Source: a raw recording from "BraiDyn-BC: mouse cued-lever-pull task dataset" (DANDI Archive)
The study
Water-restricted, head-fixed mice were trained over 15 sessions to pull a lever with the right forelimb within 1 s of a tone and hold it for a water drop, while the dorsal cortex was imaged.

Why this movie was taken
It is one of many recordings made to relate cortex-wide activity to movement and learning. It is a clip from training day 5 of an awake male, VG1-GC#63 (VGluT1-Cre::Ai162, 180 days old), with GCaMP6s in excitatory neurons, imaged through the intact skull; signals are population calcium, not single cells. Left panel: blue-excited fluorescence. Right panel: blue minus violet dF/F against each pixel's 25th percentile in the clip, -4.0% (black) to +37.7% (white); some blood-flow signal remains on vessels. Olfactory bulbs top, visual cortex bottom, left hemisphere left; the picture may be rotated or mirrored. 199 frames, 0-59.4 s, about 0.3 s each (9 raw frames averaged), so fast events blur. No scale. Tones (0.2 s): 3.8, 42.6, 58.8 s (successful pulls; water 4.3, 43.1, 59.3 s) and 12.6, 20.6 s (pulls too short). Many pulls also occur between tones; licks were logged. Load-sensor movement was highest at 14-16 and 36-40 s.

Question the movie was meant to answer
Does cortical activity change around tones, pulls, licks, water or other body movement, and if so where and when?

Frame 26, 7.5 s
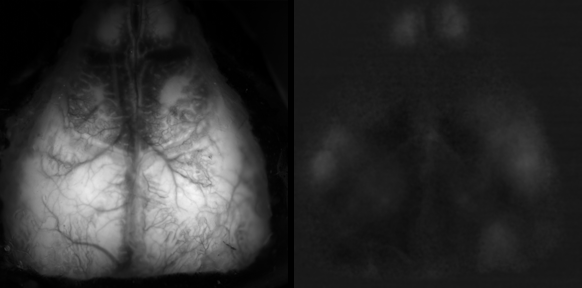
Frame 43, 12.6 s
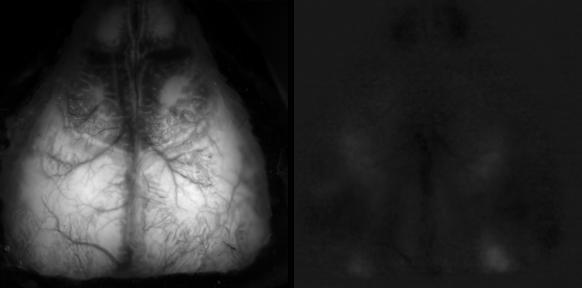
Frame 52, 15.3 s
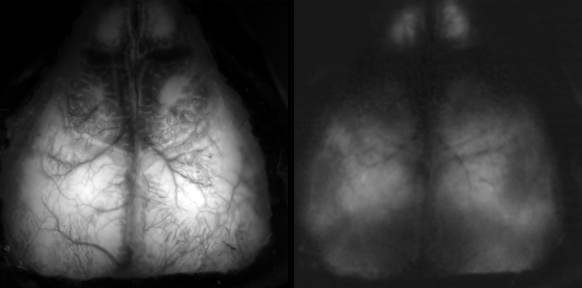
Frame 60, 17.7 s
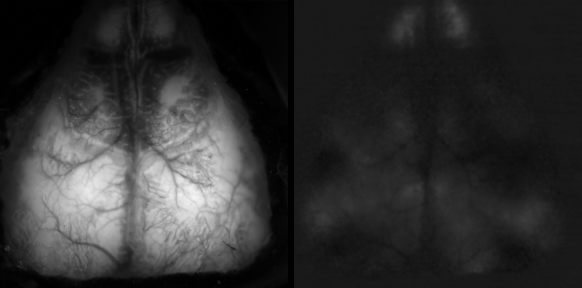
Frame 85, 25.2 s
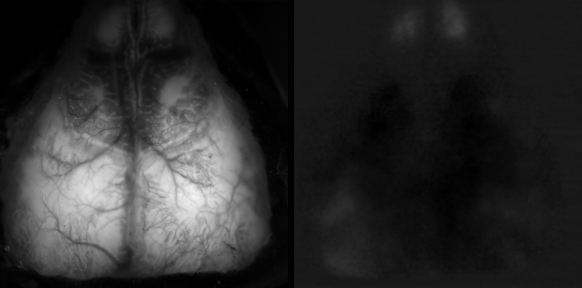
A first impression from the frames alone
A probable whisker sensory-motor pair stays low while surrounding cortex is active in pull-and-lick trials. Seen in frames: in cued trials (4.8, 13.5, 44.1, lingering at 45.6 s) lateral frontal, central and far-lateral cortex are active. Two territories per hemisphere stay comparatively low: a round medial frontal patch beside the midline and a posterolateral patch. By eye they lie close to the places that fire together on the right at 1.5 s and, more weakly, on the left at 0 and 49.2 s. At 21.9 s the posterolateral gap is clear but the medial frontal one is less so. Established: whisker sensory and motor cortex are strongly connected, and whisking often accompanies movement in mice, so high activity might be expected. Inference: the whisker loop may be suppressed or left unrecruited during lever and mouth actions, as one linked unit. Caution: the medial frontal gaps flank a bright sinus and could be partly a haemodynamic halo, and they also appear at 47.7 s after a pull without licks.

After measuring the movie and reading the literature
Whisker-like areas lag behind active limb areas
During long licking bouts, two patches on each side of the mouse cortex that are probably whisker areas stay near their usual average activity while limb areas more than double, so they look dark by comparison; a similar contrast appears in another mouse that was not licking.

Three tests went against the finding as written. The patches are not absolutely suppressed in any of 4 licking movies. The contrast is not specific to licking: in a mouse with no licks detected, both patches fall below the cortex mean in 80% of 40 limb-active frames. And the pair is not unique, since retrosplenial cortex is as low in this mouse. Whisker movement could not be tested.

What remains is a real map feature. In the long lick bouts of this clip, limb and lateral frontal cortex reach 9-13% while the medial frontal and posterolateral patches reach 3.5-5%. Both lie below the cortex mean in 3 of 3 long and 3 of 6 short bouts here, and in 20 of 22 long and 14 of 23 short bouts over four movies from three mice. Their own level is what time-shifted frames give, although in this clip it is half that of non-lick frames matched for whole-cortex signal; day 2 does not repeat this for the frontal patch. "Weakly recruited when limb maps are strongly active" fits better than "suppressed". At 37.5 s of body movement they reach 13-20%, so they can respond.

Whisker identity is inferred. Right posterolateral and right medial frontal signals covary beyond the global signal on both days, but left-side coupling is 0.07 in this clip and one other mouse is mixed. One of two right whisker-pad stimuli gave a left step near the left patch, within the range of spontaneous asymmetries. The right gap is about 19 px from the hot spot the first reader compared it with.

Blood-flow subtraction matters. Violet rises in the frontal patch and falls in limb patches. In blue alone the frontal dip in this clip is weaker (-1.26%, P 0.095), though it holds in the other three licking movies; the posterolateral dip holds in three of four. Slow decay of bursts preceding two tones probably contributes. Frame averaging could hide brief events, and one-minute excerpts limit trial numbers.

The nearest opened paper is the source, which says secondary motor cortex recovers early while limb and nose areas stay above baseline; Fig. 7c may show the maps. PMC5328594 already links barrel and motor cortex in spontaneous activity. What is left as new is the paired relative gap and its bout count, in three licking mice. That is a modest case of movement-specific cortical maps.

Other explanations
1. Active suppression of a whisker loop (0.07). For: below cortex mean in 20 of 22 long bouts; below matched non-lick frames in main. Against: no significant absolute drop in 0 of 4 movies' worth of tests (P 0.159-1.0), both stay above baseline; not lick-specific.
2. Haemodynamics or over-correction (0.2 as main cause of the medial frontal gap, 0.07 for the posterolateral). For: violet +1.4 to +1.6% medial frontal and -2.3 to -2.6% limb in licks, so subtraction enlarges contrast; at 45.6 s medial frontal is 2.3-2.8% in blue and 0.3-0.5% after subtraction. Blue-only medial frontal dip in main is -1.26%, P 0.095; blue-only posterolateral dip on day 2 P 0.101. Against: blue-only dips hold elsewhere (medial frontal P <=0.026 in 3 of 4 movies, posterolateral P <=0.005 in 3 of 4); violet-regressed blue keeps the medial frontal dip (-0.6/-0.9 vs +2.9 to +6.8), though left posterolateral is +1.9.
3. Slow GCaMP decay after cortex-wide bursts before the tone (3.3, 42.0 s), with other areas re-driven (0.3 as contributor). Against as sole cause: the 12.8 s bout has no preceding burst.
4. Posterolateral patch is partly parietal or other non-barrel cortex (0.25): about 19 px offset at 1.5 s, gap merges with a broad low posterior field.

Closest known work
Nearest opened: PMC12307678, same data: MOs returns early while limb and nose areas stay high. Left as new: the spatial pairing of a medial frontal and a posterolateral gap, and its count over bouts.
PMC5328594 (opened): a barrel neuron's spikes map onto barrel plus motor cortex of both hemispheres in spontaneous activity; same pairing, no licking or gap.
PMC8285666 (opened): whisker-cued delayed licking; wM1/wM2/wS1 separated from tongue-jaw areas; suppression is in tongue-jaw cortex after the whisker cue, and excitation reaches all recorded regions after the auditory cue.
PMC6859494 (opened): lick-tuned cells in tjM1 and wS1; cellular, no relative map.
PMC7332290 (opened): licking-task cortical maps with HL, ALM and barrel traces; abstract reports lateral barrel activation after a vibration cue; no gap in passages read.
PMC5196025 (search opening only): wM1 defined by wS1 input, drives whisking.
PMC6608481 and PMC6768091 could not be opened.

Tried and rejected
Absolute suppression: negative, 0 of 4 movies. Lick-specificity: failed in rec_16131079. Whisker mapping under anaesthesia by onset difference, asymmetry and local contrast: swamped by slow waves, 1 of 2 stimuli suggestive only. Tight same-side pair, residual r L/R: 0.07/0.73 main, 0.29/0.54 day 2, 0.48/-0.09 rec_16130980, 0.69/0.72 rec_16131117, 0.81/0.85 rec_16131079: mixed. Cross-side main: 0.56 and -0.31. Global regression itself forces negative correlations, so anticorrelation with limb patches is not counted. Uniqueness of the pair: failed, retrosplenial is as low in main and day 2. Pull-only bouts (8 in main) too varied to separate pulling from licking.
Processing: averaging 9 raw frames (0.3 s) cannot make regional gaps but hides brief firing; the 25th-percentile baseline shifts absolute zero but not the lick versus time-shift comparison; blue-minus-violet enlarges the medial frontal gap; one minute per session is a small excerpt and trials are few; projection does not apply, though light from deeper layers and neighbours blurs edges.

